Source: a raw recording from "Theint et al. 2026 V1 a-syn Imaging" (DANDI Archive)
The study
The authors inject primary visual cortex (V1) of Thy1-jRGECO1a mice with alpha-synuclein pre-formed fibrils, which seed aggregates like those in Lewy body dementias, or with a control solution. They image the awake mice through a cranial window over the following months, in the dark and during visual stimulation.

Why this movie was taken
It is one of many recordings collected to compare spontaneous and visually evoked activity; it was not chosen for what it shows. Mouse 758, head-fixed, 3 months after injection; fibrils or control is not stated. Upper layers of V1. Left: jRGECO1a fluorescence (red calcium indicator shown in gray, brighter when neurons and their processes fire). Right: same field, dF/F against each pixel's 30th percentile in the clip, black 0% to white +71%; faint flickering grain is photon noise. Aggregates are not reported. By protocol, gratings in one of 8 directions drift for 1 s, then 3 s gray; onsets and directions are not in the file. 150 frames, 0 to 59.6 s, 0.4 s apart, each averaging 4 raw frames (10 Hz), so fast events are blurred. Rigidly aligned; motion in depth remains. Smoothed; bleaching not corrected. Pixels 1.1 µm.

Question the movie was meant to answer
Which neurons and processes change in brightness during grating presentation, when, and how strongly?

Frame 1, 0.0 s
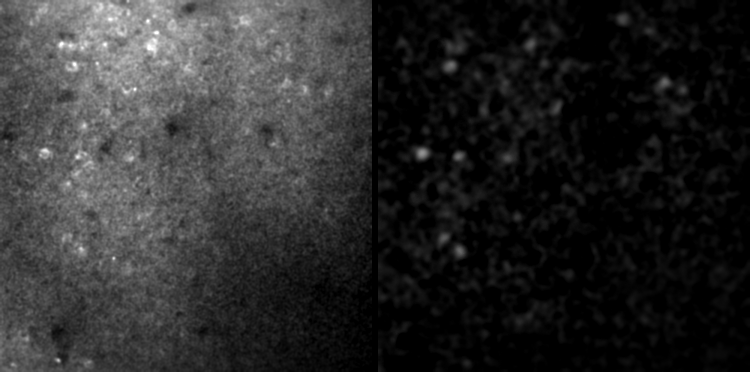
This field, about half a millimetre wide, lies in the upper layers of an awake mouse's V1, where excitatory neurons receive thalamic and local cortical input. Their somata sit in a dense neuropil of dendrites and axons. When a neuron spikes, calcium enters through voltage-gated channels and binds jRGECO1a, which brightens within tens of milliseconds and dims over several hundred, so each flash is a slowed, summed report of firing. In mouse V1, many such neurons prefer particular grating directions, so each drifting grating should recruit a different sparse subset; locomotion and arousal can also raise activity. The wider study asks whether seeded alpha-synuclein aggregation alters this activity, but this mouse's treatment is unknown.

At the start, the network is mostly quiet, with sparse activity: about half a dozen compact, soma-sized spots stand moderately above their own baselines, while the neuropil shows no coordinated rise. Some neurons that look bright in raw fluorescence show little dF/F, so resting brightness probably reflects indicator level or resting calcium rather than current firing. The dark gaps are probably vessels, and one poorly lit region, perhaps shadowed by a vessel above, will report activity less reliably. With no stimulus timing, these active cells could be spontaneous or visually driven.

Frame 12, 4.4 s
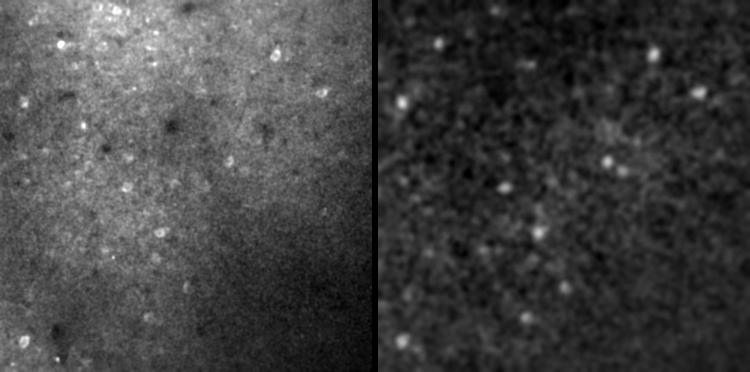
The network shifts from one small set of active neurons to another, ending with about ten well-separated somata firing together, more and stronger than at the start. The opening cells fade within a few frames, the field is nearly quiet at 2.4 to 2.8 s, and a new group builds by 3.6 to 4.4 s. Two of these cells, one near the lower left corner and one at the upper right, are already bright at 3.6 s. A cell near the left edge peaks at 1.2 s, is dim in the lull and is active again at 4.4 s. Several active cells appear as rings because the cytosolic indicator is sparse in the nucleus.

The neuropil jumps by about 10% at 0.4 to 0.8 s and stays raised to 1.6 s, then lifts again from 3.6 s to about 13% at 4.4 s, probably from shared dendritic and axonal input. Fine tissue contrast holds throughout, so loss of focus is an unlikely cause. The sharp onsets at 0.4 and 4.4 s match the 4 s grating cycle, but arousal or spontaneous firing could do the same.

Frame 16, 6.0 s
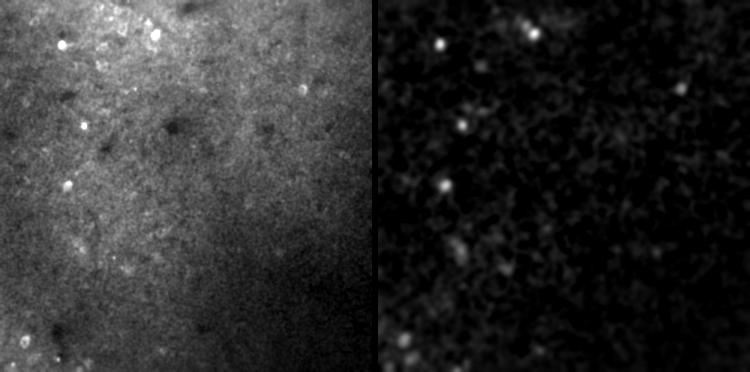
V1's shared response peaks at 4.8 s as activity passes from the 4.4 s group to other neurons, then the field settles into near-quiet. At the peak the neuropil is about 14% above baseline and roughly 17 somata are active. The central pair has dropped out and the upper-right cell has dimmed, while new somata appear near the top, in the upper centre and along the left side. The upper-centre cell is very bright at 4.8 s and about halves in each of the next two frames, like a short burst followed by calcium clearance. The left-side cell stays active to 6.0 s, probably from continued spiking, and another cell near the top brightens only at the end.

The neuropil stays raised through about 5.2 s, falls at 5.6 s and is low by 6.0 s, suggesting that shared synaptic drive has subsided. A brief visual response could end this way, but so could an arousal fluctuation.

Some swaps are faster than jRGECO1a usually decays, so slight motion in depth may have moved cells out of the plane. The 4.4 s group may therefore not be purely a firing ensemble, although the lower-left cell stays in view throughout.

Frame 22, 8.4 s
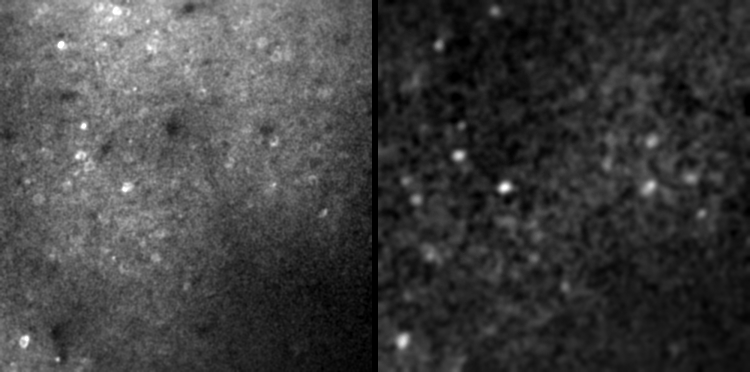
V1 stays mostly quiet until about 7.2 s, then recruits a different group of neurons, followed by a broad neuropil rise. The left-side cell dims at 6.4 s, recovers by 6.8 to 7.2 s, then fades as a left-central soma and several cells to its right appear at 7.6 s. A soma up and left of that central cell joins strongly at 8.0 s. By 8.4 s the central cell is among the brightest, and the lower-left cell, never fully silent, strengthens again.

The neuropil stays low through 8.0 s and jumps to about 13% at 8.4 s, most clearly in the upper right, probably as many dendrites and axons take up calcium together. This comes 4 s after the 4.4 s rise, strengthening the case for grating-locked drive, although arousal remains possible. The somata that lead it may be spontaneous.

The left-side cell's brief dip is not shared by the lower-left cell or a compact upper-left cell, and the silent tissue around them looks unchanged. A pause in its firing therefore fits better than a shift of focus.

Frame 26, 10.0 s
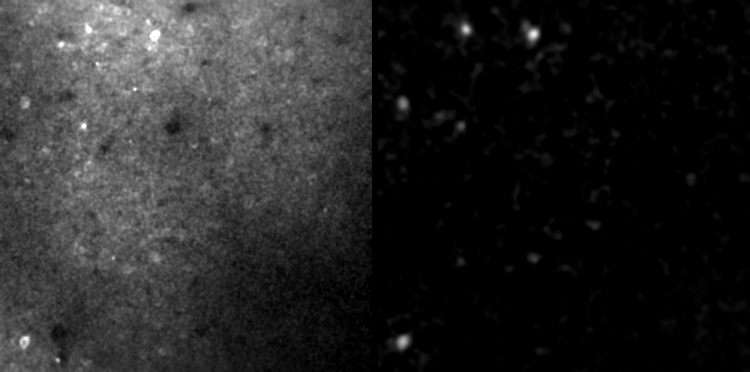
The broad V1 response peaks at about 8.8 s and then collapses, leaving only a few active neurons. The neuropil is brightest at 8.8 s, about 17% above baseline and especially strong in the upper right, as a left-edge cell, an upper-right cell and several central and lower-central somata light up. The upper-right cell is nearly gone by 9.2 s, whereas the left-edge cell stays strong and then fades to a dim ring. Two lower-central cells last to 9.6 s, consistent with longer firing or slow calcium clearance. Near the top, activity seems to pass between two adjacent neurons, the second bright by 10.0 s as another cell appears to its left.

A pulse of about a second fits brief shared drive, visual or arousal-related. The very bright central cell of 8.4 s falls to about a quarter by 8.8 s, faster than jRGECO1a's half-decay of about 0.4 s in V1 (PMC4846379), so slight motion in depth may have added to that loss. Nearly all neuropil drops to or below baseline by 10.0 s, but tissue contrast holds, so this late silence is probably mainly neural. The lower-left cell remains bright throughout.

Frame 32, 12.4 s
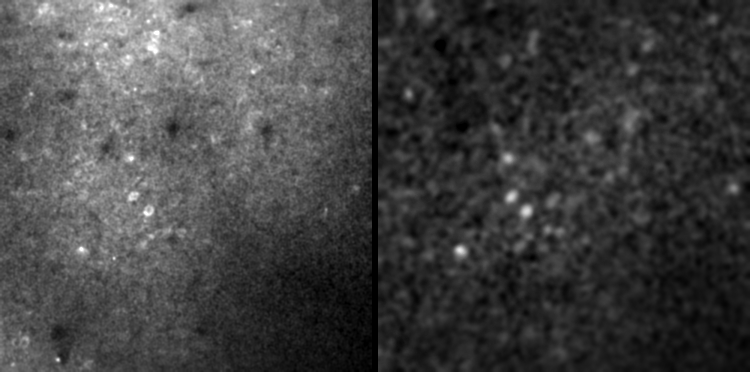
V1 falls nearly silent, then recruits another sparse ensemble as a broad neuropil response begins. The active neurons near the top and left edge fade by 10.8 s, when a close left-central pair brightens briefly. Almost no soma exceeds baseline at 11.2 to 11.6 s. The upper cell of that pair returns at 12.0 s with a neighbour to its right, and the neuropil starts to lift. By 12.4 s that neighbour heads a short chain of three active central somata, while a lower-left-central cell has strengthened from a faint signal and the first cell has dropped out.

The neuropil jumps across nearly the whole field, probably through shared calcium entry into dendrites and axons. Onsets near 4.4, 8.4 and 12.4 s now strongly suggest the 4 s grating cycle, with different somata perhaps reflecting different directions; depth motion could still contribute.

The lower-left corner cell, which I had called never fully silent, declines gradually to near baseline by 11.6 s, consistent with firing stopping and calcium clearing.

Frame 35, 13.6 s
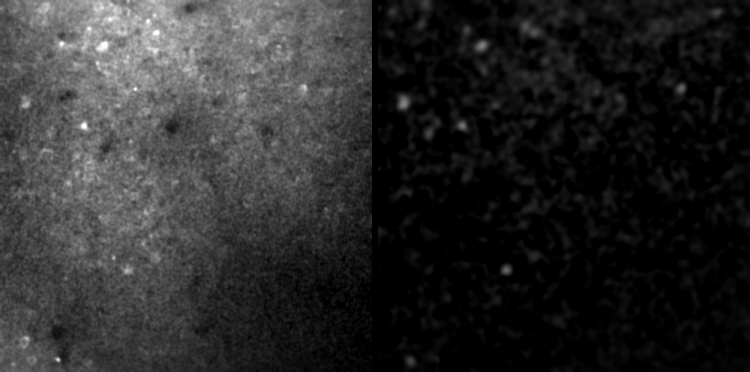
The shared V1 response outlasts the neurons that stood out at its start, then collapses by 13.6 s. The three-cell central chain and the lower-left-central cell fall to a quarter to two-fifths of their signal by 12.8 s, while the neuropil, though weaker, stays raised at about 8% through 13.2 s. An upper-central soma brightens only at 12.8 s. A left-edge neuron and an upper-right neuron then appear at 13.2 s and persist, dimmer, to 13.6 s, as a few cells near the top, left of centre and lower down stand out against the quiet field.

A neuropil rise of about a second fits brief visual drive, with the persistent cells probably still firing or clearing calcium. The four early somata fade together somewhat faster than jRGECO1a's half-decay of about 0.4 s in V1 (PMC4846379), as after one brief shared burst. Fine tissue structure and contrast hold through both the fade and the collapse, so a wholesale depth shift is unlikely and the sharp neuropil drop at 13.6 s is probably mainly neural.

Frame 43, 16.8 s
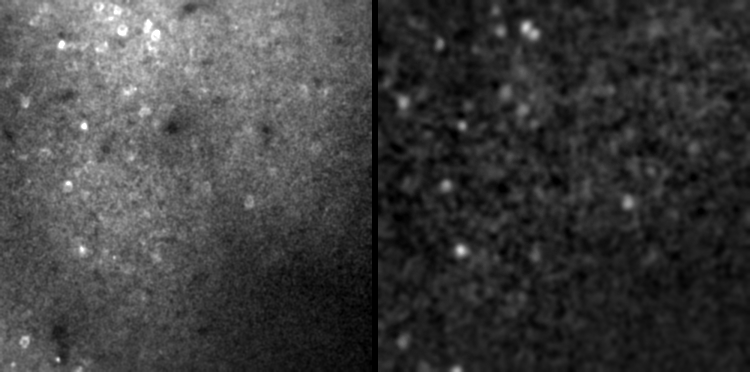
V1 stays mostly quiet for almost 3 s, with only a few neurons firing in turn, before a new shared response begins at 16.4 s. The lower-central cell strengthens at 14.0 s alongside a faint upper neuropil lift, and both have subsided by 14.8 s. An upper-left cell is then briefly very bright, fading by 15.6 s, while a neuron near the top stays bright from 14.8 to 16.4 s, which suggests repeated spiking. A left-central cell in the lower half emerges at 15.6 s and is strong by 16.4 s, as the neuropil starts to rise.

The neuropil is about 7% above baseline at 16.4 s and 10% at 16.8 s, across the field, as an immediate neighbour joins the top neuron and more somata appear on the left and right of centre. The onset falls 4.0 s after the one at 12.4 s, which supports grating-locked drive, though the rise is weaker than at 8.8 s, as a different direction or arousal level might produce. The left-central cell stays visible as the neuropil rises, so depth motion alone is an unlikely explanation.

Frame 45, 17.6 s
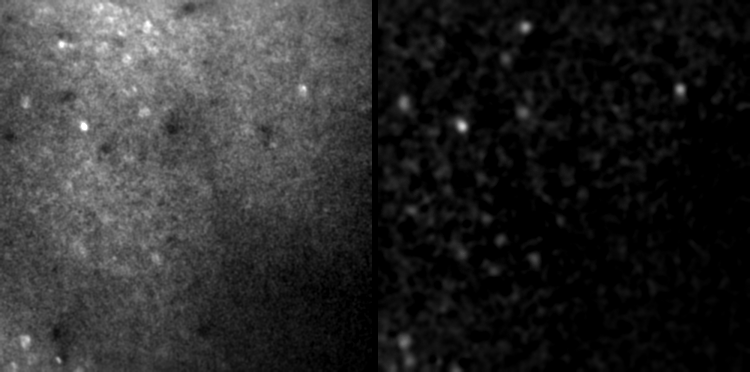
V1's shared response is brief, ending about a second after its onset and leaving a few neurons bright. The neuropil is already lower at 17.2 s and near baseline by 17.6 s. The right-of-centre soma and one on the left disappear by 17.2 s, the top neuron loses its neighbour, and the left-central cell in the lower half fades to a trace. Meanwhile an upper-left-central neuron strengthens steadily, and an upper-right one appears at 17.2 s and persists, probably from continuing spikes.

Some of this exchange is probably motion or loss of focus: fine contrast in cells and vessels falls by about a fifth at 17.2 s, the sharp rings near the top blur, and the left-edge cell dips, then returns at 17.6 s. The upper-right and left-edge signals, also noted near 13.2 s, again come about 0.8 s after the neuropil onset, so they may be a recurring late response of two particular neurons.

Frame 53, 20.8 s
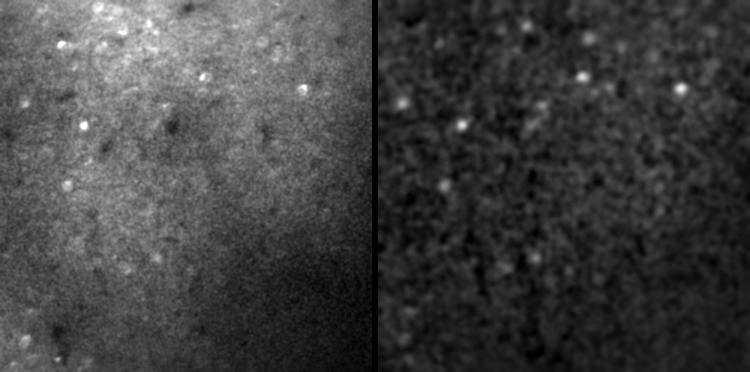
V1 passes through another sparse lull, then begins its next shared response at 20.8 s. At 18.0 s several left-side somata brighten with a slight neuropil lift, but by 18.8 s they and the upper-right neuron have faded. A right-of-centre neuron in the upper field then builds alone from a faint signal, peaking by 19.6 s, as a few dim cells accompany it; its gradual rise looks like accumulating calcium from repeated spikes. By 20.4 s it is gone and a neuron to its left is bright.

At 20.8 s the neuropil rises by about 12% across nearly the whole field, even the poorly lit region, close to 4 s after the previous onset. This again fits grating-locked drive. Fine contrast stays reduced through this stretch, so some fainter cells may be missed, but the newly bright upper neuron persists through the rise, arguing against a large local focus shift. The upper-right and left-edge pair returns here too, at the same point of the 4 s cycle as near 13.2 and 17.2 s, which strengthens the idea that both take part in a repeated response.

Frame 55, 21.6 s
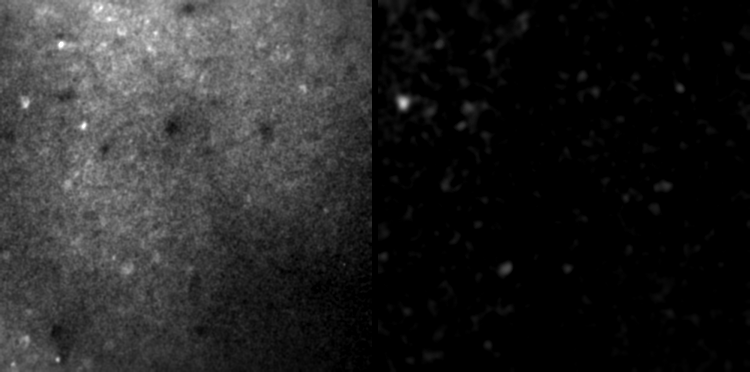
V1's shared response collapses within 0.8 s, leaving one strongly bright neuron. The neuropil is already weaker at 21.2 s and at or below baseline almost everywhere by 21.6 s, as expected if shared drive to dendrites and axons ends and calcium is cleared. The upper-right neuron dims in steps to a faint trace, plausibly indicator decay after firing stops, and the bright upper neuron likewise loses about half its signal by 21.2 s. The left-side soma below the upper-left cell holds through 21.2 s, then fades.

The left-edge neuron instead strengthens at 21.6 s, probably from further spikes, so it and the upper-right cell, though active around the same time, do not fire in step. In the lower centre, the signal passes from one soma to its left neighbour, which outlasts the neuropil. Fine tissue contrast is still reduced by about 15 to 20%, so blur or a slight depth shift may deepen the silence at 21.6 s.

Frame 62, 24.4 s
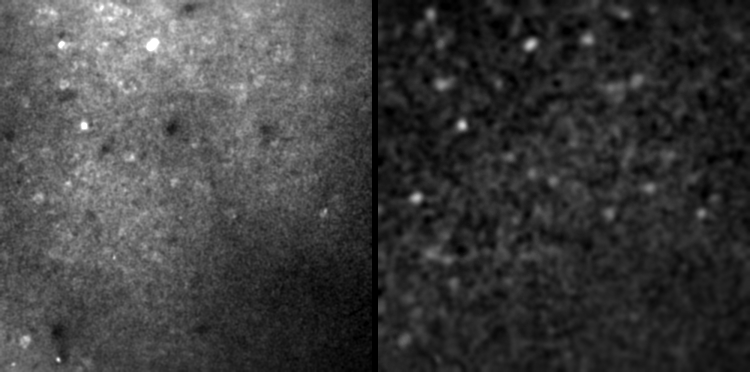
V1 falls into a lull as deep as the one at 11.2 s, then recruits neurons in turn before its next shared response begins at 24.4 s. At 22.0 to 22.4 s almost nothing exceeds baseline. The left-edge neuron drops to a trace within 0.4 s, faster than indicator decay, two bright upper-left cells dim in raw fluorescence and recover together by 23.2 s, and fine contrast of cells and vessels at 22.0 s is about 30% low, so blur or a depth shift probably deepens this silence.

At 23.2 s a lower left-edge cell and a left-central cell are active. The first is gone and the second weaker by 23.6 s. One of the two upper-left cells alone then strengthens to a peak at 24.0 s, probably from its own spiking, as a left-side soma joins.

At 24.4 s the neuropil rises across the field, including the poorly lit region, and a top neuron already faintly visible brightens sharply, like a burst. Both earlier active cells persist, making a wholesale focus change less likely. Seven onsets from 0.4 to 24.4 s, averaging 4 s apart, strengthen the case for grating-locked drive.

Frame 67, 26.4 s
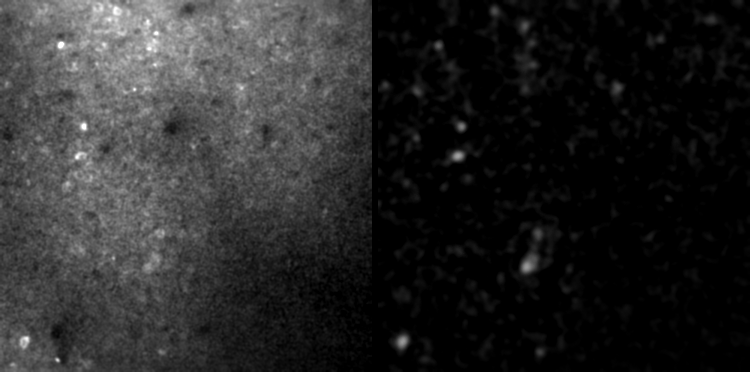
This shared response grows into the strongest so far, with well-sustained recruitment of somata, then decays over about a second. The neuropil climbs from 24.4 s to a peak of about 21% at 25.2 s, when drive to dendrites and axons is probably strongest. A left-side and a central neuron fire strongly from 24.8 s, and a lower-left-central soma joins at 25.2 s with a lower-central neighbour. Staggered onsets like these could reflect different response latencies or recurrent excitation.

The central cell peaks at 25.2 s, halves by 25.6 s and is a faint ring by 26.0 s, close to jRGECO1a decay after spiking ends. The other two strong cells stay bright through 25.6 s, probably with longer firing, then roughly halve in each frame as another left-side soma lights up and lower-central rings appear. Such stepwise decay, with tissue contrast now back to normal, fits calcium clearance better than a change of plane, so the return to baseline at 26.4 s is probably mainly neural. The lower-left corner cell remains active.

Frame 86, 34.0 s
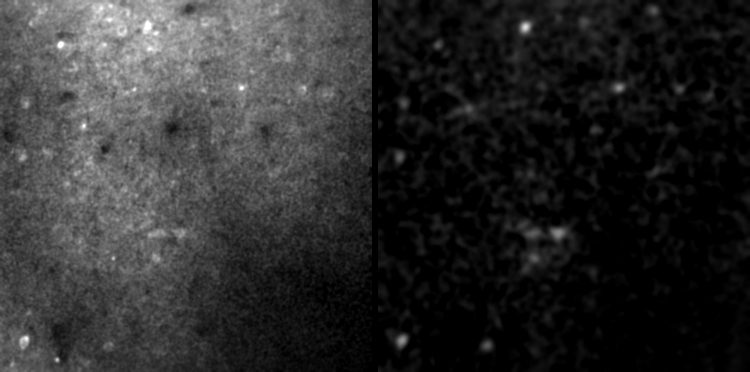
V1 goes through two more neuropil rises on the 4 s cycle, now weaker, with a slow off-cycle rise between them. At 27.6 s a close right-central pair is strong while the left-side cell stays bright. The neuropil reaches about 7% by 28.8 s, when only an upper-left corner neuron and a top neuron stand out, and about 9% by 32.8 s, low again by 34.0 s. The onsets, near 28.4 and 32.4 s, fit the cycle.

Between them the neuropil climbs gradually from 30.0 s to about 9% at 31.2 s, as large as the responses around it. Several upper and left neurons are bright at 30.4 s, then a lower-left cluster, a central and a bottom cell at 31.6 s. Ongoing arousal-related or spontaneous drive could sustain this. Tissue contrast holds, so a changed plane is less likely. The lower-left corner cell and left-side cells fade over several frames before 28.8 s, at a pace that fits calcium clearance after firing stops, and the corner cell returns by 32.8 s. The oblique streak at 28.8 s is probably a dendrite.

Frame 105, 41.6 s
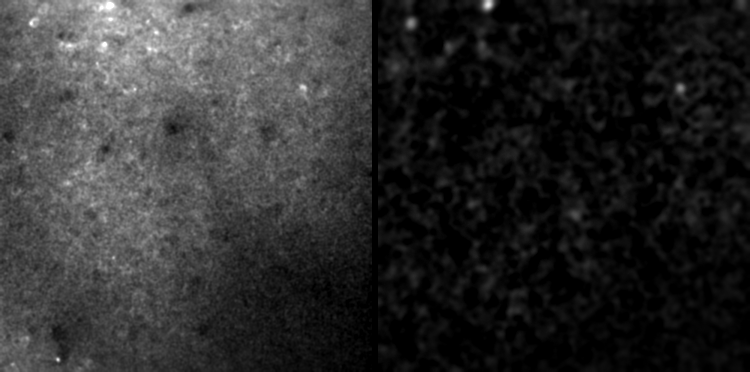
V1 falls from scattered firing into the deepest silence yet, then recovers into another broad response. At 35.2 s two left-side somata, the lower-central pair and the lower-left corner cell are active, but by 36.4 s nearly all are lost. At 37.6 s almost every pixel is at or below baseline, and at 38.4 s the field is about 12% below it, with one central neuron briefly active alone. Tissue contrast and silent structure hold into the lull, so it probably reflects a real fall in neuropil calcium. A grating response was due near 36.4 to 36.8 s, but the neuropil only returns to baseline there, so V1 seems to have missed one or answered too weakly to see.

By 39.2 s the lower of the two left-side somata returns very strongly, with an upper-left-central neuron, while the neuropil is only starting to recover. At 40.4 s the neuropil rises everywhere, by about 8%, including the poorly lit region, on the 4 s cycle. Both strong cells have gone, and left-central, central and upper-right somata have joined a persistent top neuron, which argues against a complete change of plane. The neuropil is below baseline by 41.2 s, so shared drive has probably subsided.

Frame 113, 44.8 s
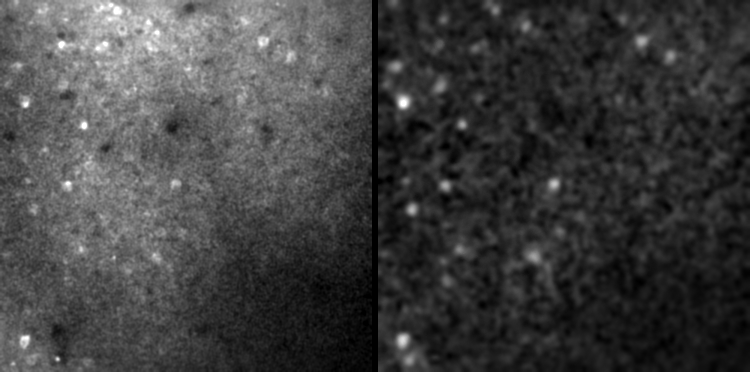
V1 drops back into a near-silent state, then recruits about a dozen neurons as another shared response begins. After a slight neuropil lift at 42.0 s with two right-side somata, most of the tissue is at or below baseline at 42.8 s. A left-side neuron strengthens to 43.2 s, and a close left-central pair flares at 43.6 s but is gone by 44.4 s; with no broad rise yet, these are probably spontaneous or locally driven.

The neuropil lifts at 44.4 s and is higher almost everywhere by 44.8 s, about 4 s after the 40.4 s rise, which again fits grating-locked drive. An upper-left and a central soma join abruptly at 44.8 s, while the lower-left corner cell strengthens in steps, as repeated spiking would produce. That cell and two left-central ones stay in view throughout and the silent tissue looks unchanged, arguing against a wholesale focus change. A bright upper-right cell loses more than four-fifths of its signal between 44.4 and 44.8 s, faster than indicator decay alone, so small local movement may still affect some cells.

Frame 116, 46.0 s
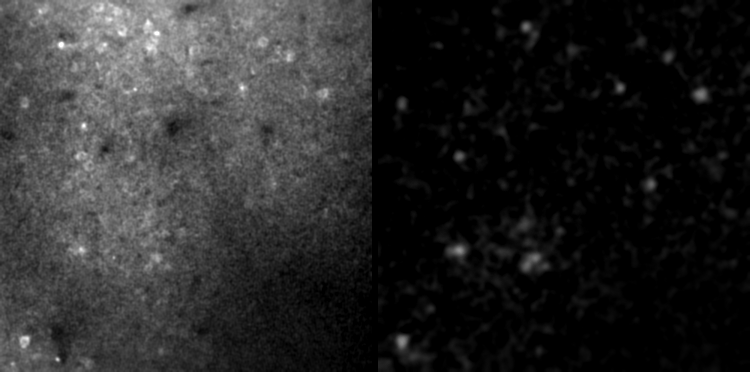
V1's shared response lasts through 45.6 s, and one neuron fires especially strongly before activity collapses. A lower-left-central soma goes from faint at 44.8 s to the brightest in the field at 45.2 s, probably a burst of spikes, and stays bright at 45.6 s. A short curved process beside it and an oblique one nearby appear only at 45.2 s. They are probably dendrites, perhaps the first its own, either filling with calcium or drifting into the plane. The left-edge neuron peaks at 45.2 s and then dims in steps, as expected when firing stops and calcium clears, while a lower-central pair persists.

By 46.0 s nearly all neuropil is at or below baseline, consistent with the end of a grating response. The burst cell falls to about 40% within 0.4 s, close to jRGECO1a's half-decay of about 0.4 s in V1 (PMC4846379), so it has probably just stopped firing. The left-central soma vanishes faster than that, and new somata emerge at the right. The silent tissue keeps its structure and contrast, however, so the collapse is probably mainly neural.

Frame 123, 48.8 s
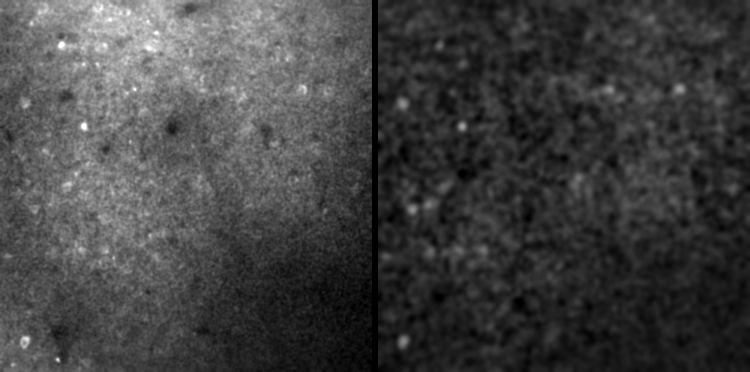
One left-side neuron probably fires a burst as V1 sinks into silence, before another shared response starts on the 4 s cycle. That neuron goes from a faint ring at 46.0 s to the brightest soma at 46.4 s, and is still active at 46.8 s. The compact cell just above it barely changes in raw fluorescence meanwhile, which favours its own spiking over a focus shift.

By 47.2 s almost no pixel exceeds baseline, the field is about 9% below it, and the lower-left corner cell had already dropped sharply by 46.8 s. Small static bright spots keep their contrast against the dimmer tissue, which argues against lost focus or lost signal across the whole image. The lull is therefore probably a real fall in calcium throughout the neuropil.

At 48.0 s an upper-right neuron is active and the neuropil recovers, weakly and mainly in the lower half. By 48.4 s it has risen everywhere, 4 s after the previous onset, and the compact left cell brightens. The neuropil strengthens further to about 12% by 48.8 s, probably from shared grating drive. The corner cell, a left-edge neuron and a left-central pair now stand out.

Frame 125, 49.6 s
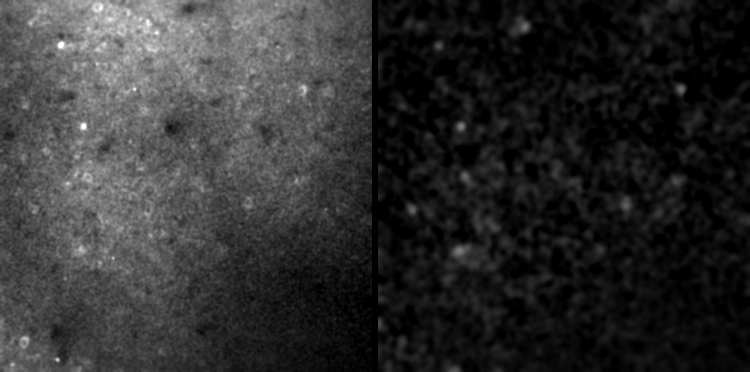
V1's shared response ends within about 0.8 s of its 48.4 s onset, leaving scattered neurons active. Most neuropil falls by 49.2 s and stays near baseline at 49.6 s, as expected when grating drive to dendrites and axons stops and calcium clears. An upper-right neuron outlasts it, still visible at 49.6 s, probably from longer firing or slow decay, while the lower-left corner cell fades in steps.

As the neuropil drops, a left-central soma flares at 49.2 s and is mostly lost 0.4 s later, with a ring now near its place. A right-central soma instead strengthens from a faint signal to a clear ring, and a cell near the top appears. These late signals are probably spikes after the shared drive, because the silent tissue keeps its structure and contrast, although the left-central soma fades faster than indicator decay. The two bright upper-left cells rise and dim together, but only slightly, which is weak evidence for co-firing.

